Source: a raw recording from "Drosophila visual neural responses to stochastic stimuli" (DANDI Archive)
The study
T4 (light edges) and T5 (dark edges) are direction-selective neurons of the fly optic lobe that compare signals from neighbouring points in space. T4 receives excitation from Mi1 and Tm3 and inhibition from Mi4 and the amacrine cell CT1. The authors altered ion channel expression in single cell types to ask how input timing relates to the speed tuning of motion detection.

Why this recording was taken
One of many across genotypes. By its label it is a genetic control, with the CT1 driver but no manipulation, in a living female fly. T4 and T5 express GCaMP6f (brighter when calcium rises), imaged by two-photon at 930 nm. Left: fluorescence, fixed contrast. Right: dF/F against each pixel's 25th percentile in the clip, black -30.2%, white +449.1%, dim pixels damped. Raw frames 1-780 of 12762, 4 averaged per frame (about 0.31 s at the stated 13 Hz; a 3 Hz header is taken as an error), 0 to 59.69 s. Already motion-corrected, so black margins and jumps are possible; stripes or uniform flicker are probably stray stimulus light. The session included sine-wave gratings, but stimulus times in this clip are not stored. No scale; orientation uncertain. Not chosen for its content; may be uneventful.

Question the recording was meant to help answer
How do T4 and T5 respond to visual motion when CT1 is not manipulated, as a comparison for manipulated flies?

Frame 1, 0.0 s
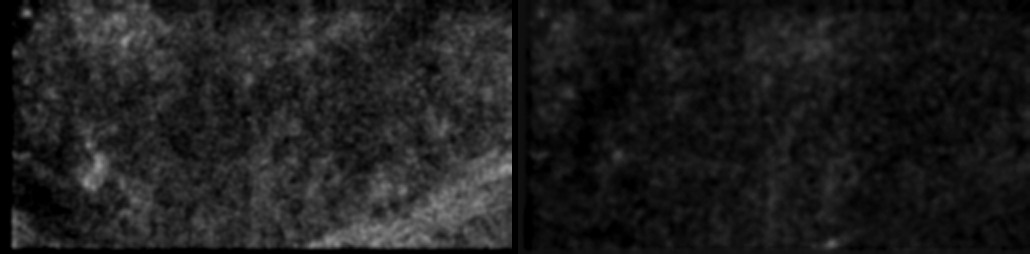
T4 and T5 neurons turn changing light into a direction signal. T4 dendrites in the medulla read light edges and T5 dendrites in the lobula read dark edges. Other work shows that both send axons to four lobula plate layers, one per preferred direction, and that each cell samples only a small patch of the visual field. A T4 cell compares excitation from Mi1 and Tm3 with inhibition from Mi4 and CT1 at neighbouring points, so the relative timing of these inputs should set which speeds drive it best. CT1, one huge amacrine cell, is known to work as many nearly independent local compartments and also contacts T5. Here CT1 carries its driver but is unaltered, so the recording asks how T4 and T5 respond with that inhibition intact.

At this moment the population is close to rest. GCaMP6f gives a dim, mottled signal across what is probably T4/T5 neuropil, while dF/F stays near baseline nearly everywhere, with only faint patches and streaks that noise could explain. The brighter oblique band at one edge and the compact bright spot opposite barely stand out in dF/F, so they more likely reflect dense or strongly expressing processes than active cells. Layers and single cells cannot be assigned from this frame.

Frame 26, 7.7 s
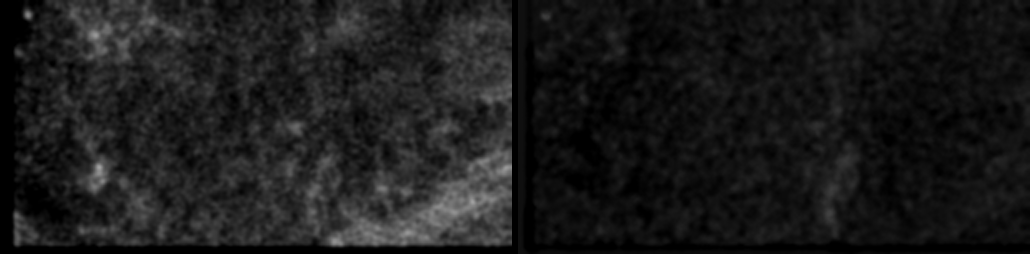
The T4/T5 population stays mostly quiet, but a few small sites become active one at a time. The strongest is a V-shaped group in the upper neuropil, on the side away from the oblique band, which starts to rise at about 4.0 s, reaches roughly 150% dF/F at 4.6 s and is almost gone by 4.9 s. A pair of neighbouring spots, absent at 6.2 s, then reaches about 95% dF/F at 6.5 s and has mostly faded by 7.4 s. Rises and falls within about a second fit brief calcium transients in one or a few terminals or neurites, which GCaMP6f can follow. At 7.7 s an elongated streak shows weakly in dF/F, possibly calcium in a process, though slight tissue movement or stray light could also produce it.

The oblique band brightens locally at 1.2 s and again at 6.5 s, so it may not be purely structural, but its place at the frame edge makes motion a rival explanation. The steady compact spot still looks like strong expression. A moving stimulus driving many cells would probably recruit many sites together, and none do here.

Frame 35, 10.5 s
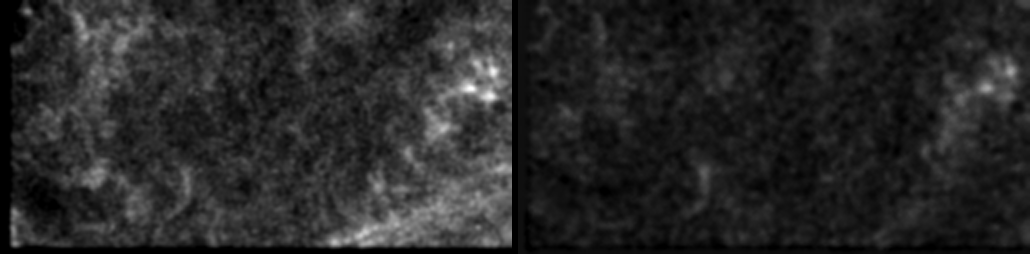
Part of the T4/T5 population now becomes active together, the first grouped response in this clip. Near the oblique band, neighbouring sites begin to brighten at about 9.2-9.5 s, strengthen by 9.8 s and form a cluster of bright spots by 10.2 s, with a weaker arc trailing toward the band at 10.5 s. The spots rise largely in place over about a second, and dF/F rises with them, which fits calcium building up in adjacent terminals or dendrites. Because neighbouring T4/T5 cells view neighbouring points in space, a moving edge or grating could recruit such a patch. Other flies recorded in the same kind of session also activate a fixed group at about this time, so a scheduled stimulus is likelier than spontaneous activity or a focus shift. The direction layer cannot be assigned.

A thin curved process also appears at 10.5 s, away from the cluster, perhaps a single active neurite. The earlier elongated streak is gone by 8.0 s, an abrupt loss that makes stray light or movement likelier than I suggested.

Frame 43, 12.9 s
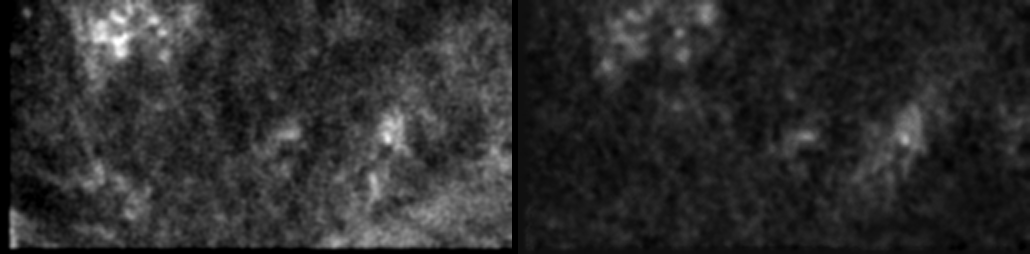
T4/T5 cells now respond in sequence, as expected when something moves across a retinotopic array. The relay starts at 10.8 s with one compact site at the outer end of the neuropil, away from the oblique band, and spreads into a curved row of sites at 11.1-11.4 s. Its strongest activity then moves along the neuropil to new sites at 11.7, 12.0, 12.3 and 12.9 s, curving toward the band and the earlier cluster, so it crosses most of the imaged neuropil in about two seconds. Sites left behind largely fade within about a second, so the patch is probably a relay of different cells or terminals, each with a brief calcium rise, rather than shifting tissue. A drifting edge or bar is the likeliest driver, because other flies recorded in the same kind of session sweep at the same time, although the direction layer remains unknown.

The earlier cluster persists through 12.0 s and fades by 12.6 s, while a third group near the upper edge, visible from 11.1 s, strengthens and spreads but stays largely in place. These may be other layers, or cells viewing other parts of the visual field. The thin curved process faded by 10.8 s.

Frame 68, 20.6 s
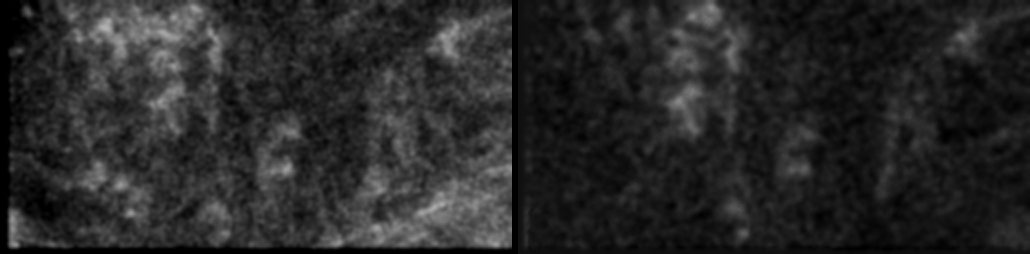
The T4/T5 relay finishes, and activity settles into a rhythm at fixed sites. The front runs along an arc beside the oblique band to the frame edge by 13.5 s and is diffuse by 14.2 s. On the opposite side, upper-edge spots then pulse at about 13.8, 15.4, 16.9, 18.8 and 19.7 s, and on several pulses the strongest signal steps outward about 0.3 s later. Beside them a column of sites brightens from 15.4 s, peaks near 18.2 s and remains raised in dF/F at 20.6 s. A small site midway across the neuropil is bright by 16.6 s and also persists, with another near the column's far end.

GCaMP6f decay alone would not hold a signal for four seconds, so these cells probably receive renewed input. A repeating visual cycle could pace the pulses, as could rhythmic movement of the fly that sweeps the image across their receptive fields. The outward step argues against focus flicker, which should dim neighbouring sites together. Most of these sites lie off the path of the relay, so cells with another preferred direction could explain the new location, but the layer is unknown.

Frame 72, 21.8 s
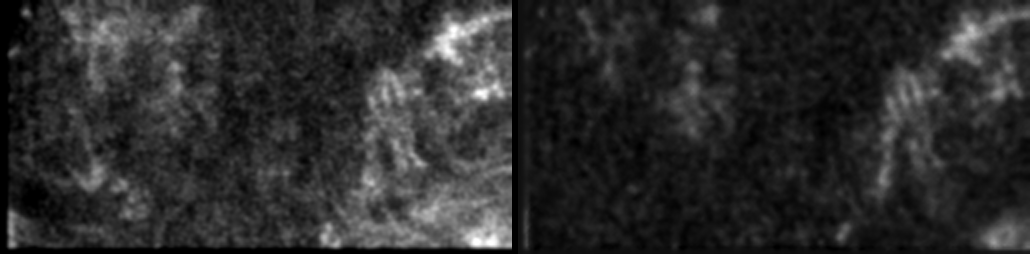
T4/T5 cells away from the oblique band go through another beat of their rhythm, while cells near the band become strongly active. The upper-edge group flares at 20.9 s, a little over a second after its last pulse. Its strongest activity then steps outward to neighbouring branched processes at 21.2 and 21.5 s, and largely fades by 21.8 s. This repeats the outward step of earlier pulses, so it is a short local relay that need not mark a new stimulus. The midway site nearly vanishes by 20.9 s and the column weakens more slowly, consistent with GCaMP6f decay once drive stops.

Near the band, a compact group that was already weakly raised brightens at 20.9 s, and activity extends along an arc toward the frame edge by 21.8 s. A neighbouring set of parallel neurites brightens, dims at 21.2 s and returns. These sites rise in place, so the cells may be tuned to a different feature from those in the relay at 10.8-13.5 s. The band's texture also changes, so a focus shift may contribute here, but it would not explain the ordered steps in the other group.

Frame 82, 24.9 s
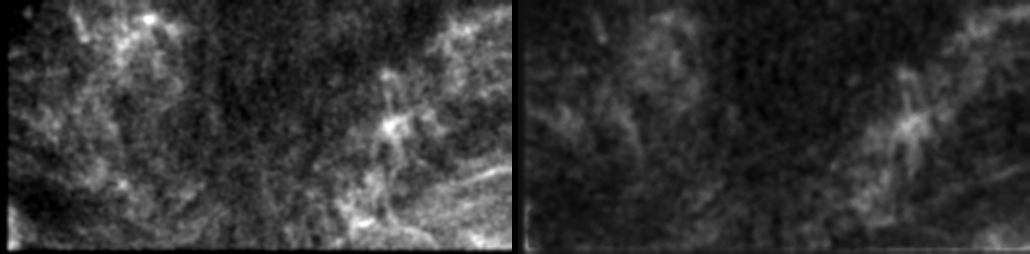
T4/T5 activity near the oblique band is sustained for about two seconds, then another ordered sweep arrives. The parallel neurites there stay raised in dF/F from 21.8 to 24.3 s, with their bend strongest at 22.5-22.8 s and still bright at 24.3 s. That is long for GCaMP6f decay alone, so these cells probably keep receiving input, while the arc beyond them weakens from about 23.4 s.

The sweep begins at 23.7 s, when a group low in the neuropil, on the far side from the band, lights up, and it passes to a diffuse group in mid-neuropil at 24.0 s. At 24.3 s a column of discrete spots, perhaps separate terminals, flares closer to the neurites, and by 24.9 s it is gone and activity fills sites along the neurites and band. Mid-neuropil is crossed about 12.3 s after the sweep at 10.8-13.5 s reached it, in the same direction and along much the same strip. A second edge or bar moving the same way is therefore likely, and other flies in this kind of session sweep at this time too. The neurites' shape and texture elsewhere change at 24.9 s, so a focus shift may add to that last step, but would not readily explain the earlier advance.

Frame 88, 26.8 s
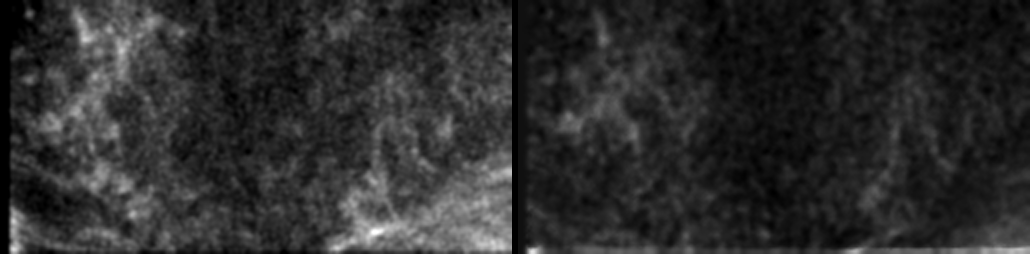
The T4/T5 relay reaches the end of its path beside the oblique band and shuts down, while cells on the opposite side stay moderately active. Its front is strongest at the hub beside the parallel neurites at 25.2 s and extends along the arc toward the frame edge, then mostly drops away by 25.5 s. Two thin arms from the neurites' bend stay weakly raised in dF/F and fade through 26.8 s. Loss of drive followed by GCaMP6f clearance would give this fast-then-slow fall, probably as the stimulus left these cells' receptive fields.

Across the neuropil, a branched process is strongest at about 25.2-25.8 s, and by 26.5-26.8 s the signal is stronger at a neighbouring outer site. That could be a weak outward relay, but it is far less clear than the earlier ones.

The neurites and band also change form from 25.2 s, and dF/F rises along the bottom border at 26.5-26.8 s, so tissue movement or a focus shift probably exaggerates the drop. The continuing signal on the opposite side argues against a simple field-wide loss of focus.

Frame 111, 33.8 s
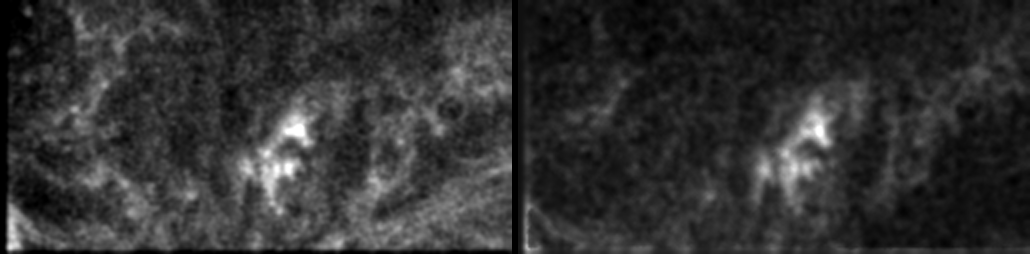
After about six seconds with little activity, T4/T5 cells fire in a new relay that moves away from the oblique band. Sites beside the band's end of the neuropil brighten at 32.9 s, and the strongest signal passes to an arched group farther in at 33.2-33.5 s. By 33.8 s it is in a branched, finger-like cluster in mid-neuropil, at about 400% dF/F. Each step lights new sites as the last ones dim, as an edge or bar crossing receptive fields in turn would do, and the direction is opposite to the sweeps at 10.8-13.5 and 23.7-25.2 s. Other flies in this kind of session also sweep at this time, so a scheduled stimulus is much likelier than spontaneous activity.

During the lull, cells on the side away from the band keep only weak, shifting signals, including a small site at 29.2-30.2 s. One thin neurite near the band, a remnant of the earlier arms, stays faintly raised through 32.6 s.

The band and nearby neurites change form again at 33.8 s, so focus may have shifted too, but it would not move strong local peaks in order from one group to the next.

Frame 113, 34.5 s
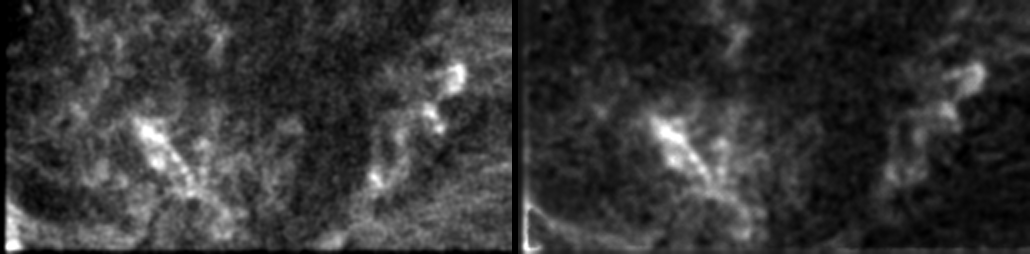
T4/T5 activity keeps sweeping through mid-neuropil away from the oblique band. The strongest GCaMP6f signal moves to neighbouring sites at 34.2 s, while the fingers lit at 33.8 s weaken, and by 34.5 s it has reached an elongated row of spots farther out, perhaps a string of terminals. Sites just crossed lose more than half their dF/F in about 0.3 s, which GCaMP6f can follow if calcium entry stops abruptly.

This relay runs along a strip parallel to the one used by the sweeps toward the band at 10.8-13.5 and 23.7-25.2 s, with little overlap, so it probably uses different cells. Other work shows that adjacent lobula plate layers carry opposite preferred directions (PMC7069908), so two neighbouring layers would fit, although neither can be named here.

Near the band, a chain of sites already faintly visible at 33.8 s brightens in place through 34.5 s, so a second population, perhaps viewing another part of space or tuned to another direction, is recruited as the first relay moves on. The chain's stable outline argues against tissue movement or focus explaining the sweep.

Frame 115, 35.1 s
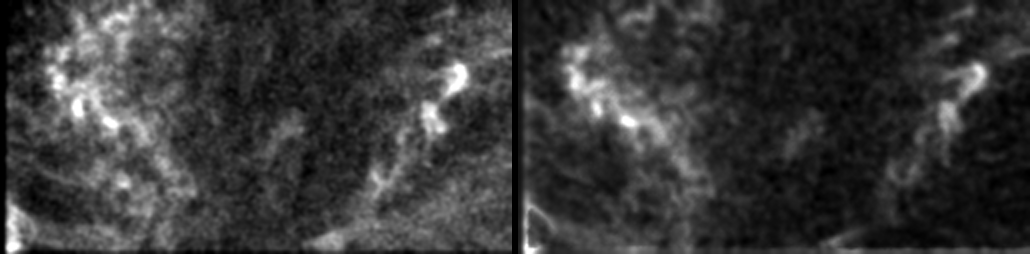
The T4/T5 relay keeps moving away from the oblique band and reaches the outer neuropil. Its strongest GCaMP6f signal passes from the row of spots to a bent group just beyond it at 34.8 s, then to a string of separate spots farther out at 35.1 s. The last sites crossed keep a weaker dF/F trail, as expected when calcium entry has moved on while the indicator clears. The chain near the band holds its position, so whole-tissue displacement cannot explain the advance.

A second, smaller group near the neuropil's upper edge steps outward over the same frames. Two parallel relays would fit one extended edge or grating bar crossing cells that view different parts of its length, although separate layers with matching maps are possible.

The chain itself dims slightly at 34.8 s and recovers by 35.1 s, possibly from focus, but does not travel. Those cells probably receive continuing or repeated input, or are tuned to a different feature of the stimulus.

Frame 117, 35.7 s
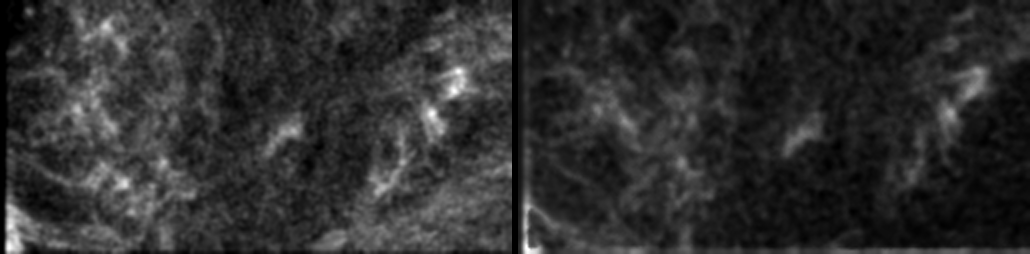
The outward T4/T5 relay ends as the cells at its leading edge lose their calcium signal and no comparable group lights up beyond them. The string of spots that was brightest at 35.1 s falls sharply in dF/F by 35.4 s and more slowly by 35.7 s, while its two strongest sites dim roughly in place. Calcium entry stopping and GCaMP6f clearing would give this pattern, probably because the edge or bar has left these cells' receptive fields. A focus shift may steepen the first drop, but the chain near the band keeps its outline and fades only gradually, so its cells either lose drive later or still receive some.

Between the two populations, an isolated elongated patch, faint at 35.1 s, strengthens by 35.4 s and holds through 35.7 s in both fluorescence and dF/F. This may be one cell's terminal or a few neighbours starting to respond as a new bar arrives, but it does not travel, so it cannot yet be called the start of another sweep.

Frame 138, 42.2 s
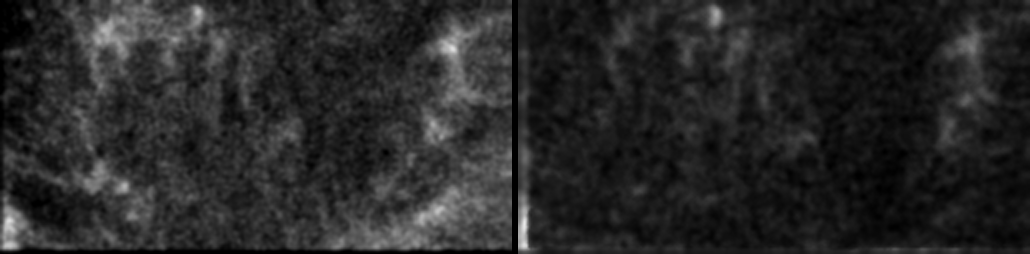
T4/T5 activity shifts from travelling to staying in place, and cells on both sides of the neuropil pulse about every two seconds. The chain near the oblique band strengthens by 36.9 s and gains bright spots along its end toward the frame edge, so the fade I described at 35.7 s was not its final decline. Those added spots weaken from 37.8 s, but the chain's core brightens again at about 39.7 and 41.5 s before falling by 42.2 s. Across the neuropil the outer cells quieten, while the upper-edge group pulses at 37.2, 39.1 and 41.2 s, and each time its strongest signal steps outward about 0.3 s later, as in its earlier pulses.

GCaMP6f largely clears between pulses, so these cells probably receive renewed input each time. A repeating visual cycle could pace it, as could rhythmic movement of the fly shifting the image on its eyes. A slight sideways tissue movement accompanies the rhythm, but the ordered outward steps argue against movement or focus alone. The isolated mid-neuropil patch persists, fading without travelling, so it did not begin another sweep. A thin process at 38.8 s and the chain's changing outline suggest that focus also shifts a little.

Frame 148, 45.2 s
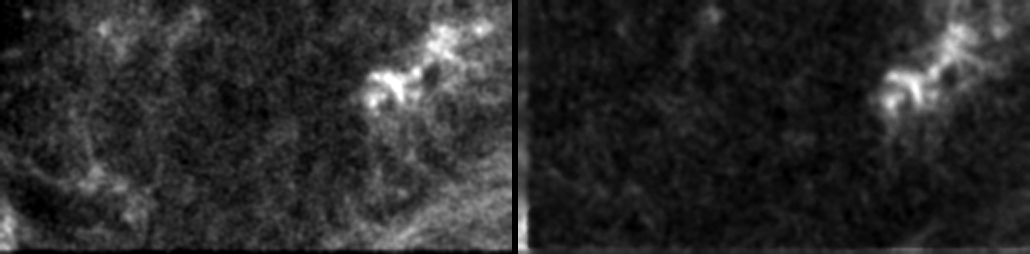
A large group of T4/T5 sites near the oblique band switches on together after a quieter interval. Through 44.6 s the old chain there loses its lower sites, leaving one patch moderately raised in dF/F. That patch brightens at 44.9 s, and by 45.2 s it is part of a bright, continuous structure that ends in finger-like branches toward mid-neuropil, where signal was near baseline. A rise within about 0.6 s fits rapid calcium entry into adjacent arbors, and the strong dF/F makes a focus shift alone unlikely, although the band's texture changes too.

The spread from the band's end inward resembles the first steps at 32.9-33.5 s, so another relay away from the band may be starting. Sweeps so far began at about 10.8 and 23.7 s toward the band and 32.9 s away from it, and this onset comes about 12 s after the last, the spacing seen within the first pair. That order points to a stimulus schedule rather than spontaneous activity, but remains an inference without stimulus times.

The isolated mid-neuropil patch brightens again at 42.8-43.1 s before fading. One small upper-edge site stays high, at about 190-290% dF/F, until 44.6 s and then falls as the flare begins, so it does not join it.

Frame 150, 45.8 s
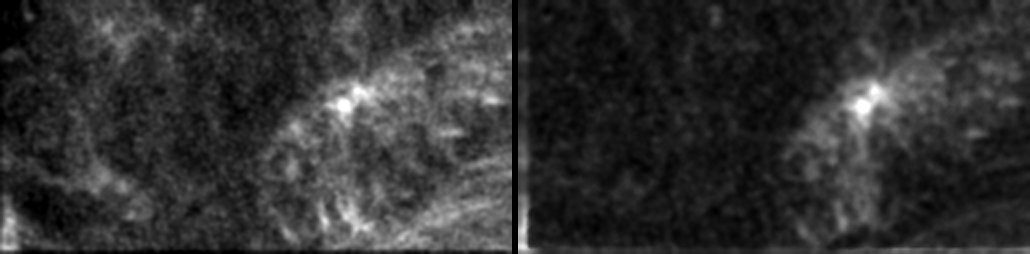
The T4/T5 group that switched on at 45.2 s was probably the start of another relay, because activity now moves away from the oblique band toward mid-neuropil. The strongest GCaMP6f signal gathers at the inner end of the structure by 45.5 s, then appears at two compact sites slightly farther out by 45.8 s, while the branches toward the frame edge fade to a diffuse dF/F trail. A dark gap in the tissue beside them stays put, which argues against sideways movement.

Lower in the neuropil, thin parallel neurites brighten at 45.5 s, and weaker sites farther out join by 45.8 s as the first neurite dims. Advance at both levels would fit one extended edge or grating bar crossing many receptive fields, in the same direction as the 34-35 s sweep. However, the band's texture changes and a broad area of neuropil brightens faintly, so a focus shift may exaggerate the spread. The upper-edge cells still do not join.

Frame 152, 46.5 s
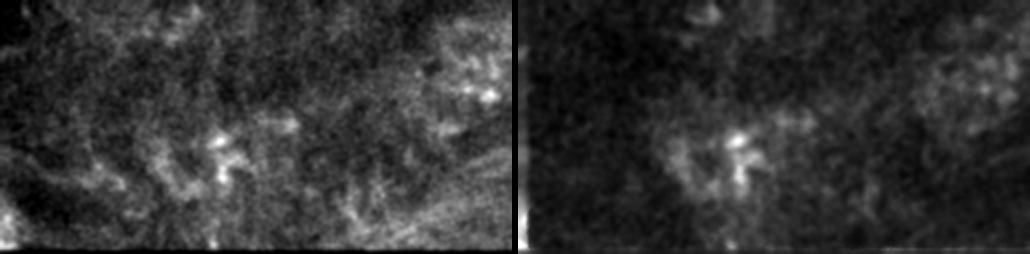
The T4/T5 relay that began near the oblique band crosses mid-neuropil and reaches the outer part, confirming the sweep suspected at 45.8 s. The strongest GCaMP6f signal passes from the compact pair to a single site and a ring-like group beyond it at 46.2 s, then to a branched cluster with a curved band of weaker sites ahead of it at 46.5 s. The pair has largely faded by 46.2 s, so each cell or small group seems to be driven only briefly, as when an edge or bar crosses its receptive field. The outer neuropil stays in place and the dF/F peak moves, which disfavours tissue displacement, although focus may sharpen the fade.

Two other populations rise by 46.5 s. A mottled group toward the frame edge brightens behind the wave, possibly a following grating cycle, and the upper-edge cells, which I said did not join, now brighten too. Their later start would fit receptive fields reached later in the sweep. The lower parallel neurites dim meanwhile.

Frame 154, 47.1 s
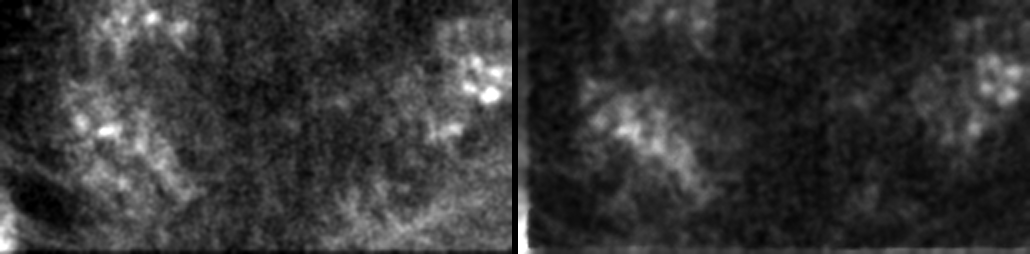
The T4/T5 relay keeps moving away from the oblique band, and its front is now a whole row of sites active together. The curved band that was weakly raised ahead of the branched cluster becomes the strongest GCaMP6f signal at 46.8 s, while that cluster falls nearly to background. By 47.1 s the row is dimmer, and activity has spread to spots just beyond its outer side. Because the row rose in place before peaking, successive recruitment explains the advance better than tissue shift. Its cells probably view points along the same edge or bar, so they are driven almost simultaneously.

The upper-edge group also extends outward over these frames, repeating the parallel relays seen at 35.1 s and fitting one extended stimulus crossing both sets of receptive fields.

The group toward the frame edge instead resolves into a few strong, discrete spots, perhaps terminals, that strengthen without travelling. This weakens my suggestion of a following grating cycle sweeping inward; separately tuned or repeatedly driven cells are as plausible, and focus may sharpen them.

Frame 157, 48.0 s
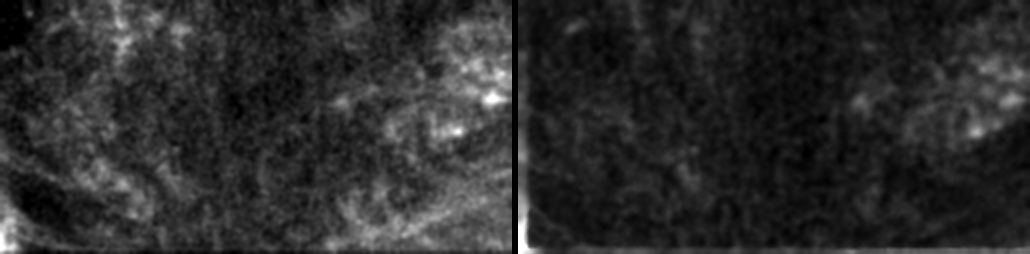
The outward T4/T5 relay ends when its last row of cells shuts off together and no group beyond it takes over. Their GCaMP6f signal drops sharply by 47.4 s. A weak dF/F trace along the same line then fades more slowly, nearly reaching baseline by 48.0 s. This fade in place fits calcium entry stopping and the indicator clearing, probably because the edge or bar has left these receptive fields. The upper-edge group loses most of its dF/F by 47.4 s as well, which fits a shared stimulus ending for both relays.

The cells toward the frame edge stay active. Their strongest spots dim, but moderate dF/F spreads along the group's lower border by 47.7-48.0 s, so some still seem to be driven. An outward sweep followed by lingering activity near the band also occurred at 34-40 s, and its return strengthens the case for a repeating stimulus. The band's fibres sharpen at 47.7 s, so focus may alter the spot pattern. A small mid-neuropil site brightens at 48.0 s, too briefly to interpret.

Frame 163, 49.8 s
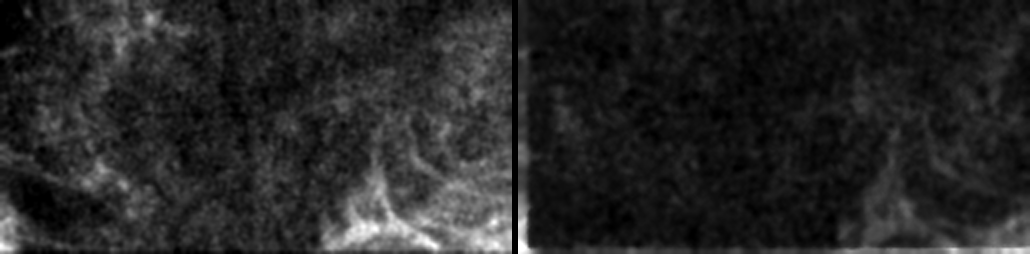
The T4/T5 cells toward the frame edge lose the activity that outlasted the sweep, and no new relay begins. Their discrete spots are mostly gone by 48.6 s, while diffuse dF/F fades more gradually and is near baseline by 49.8 s. Drive ending and GCaMP6f clearing would give this decline.

As they fade, thin curved processes appear below them at 48.3 s, the boldest is strongest around 48.9-49.2 s, and all weaken by 49.8 s. These are probably bundles of T4/T5 neurites running into the neuropil. The tent-shaped junction where they meet the oblique band brightens over the same frames, as a similar junction did at 24.9-26 s, just after the earlier sweep toward the band. Tissue on the far side of the neuropil keeps its structure meanwhile. Calcium in the neurites after a sweep is therefore at least as likely as a shift of the imaging plane into a fibre tract, though the brighter dF/F border means local movement cannot be excluded. Elsewhere the neuropil stays near baseline.

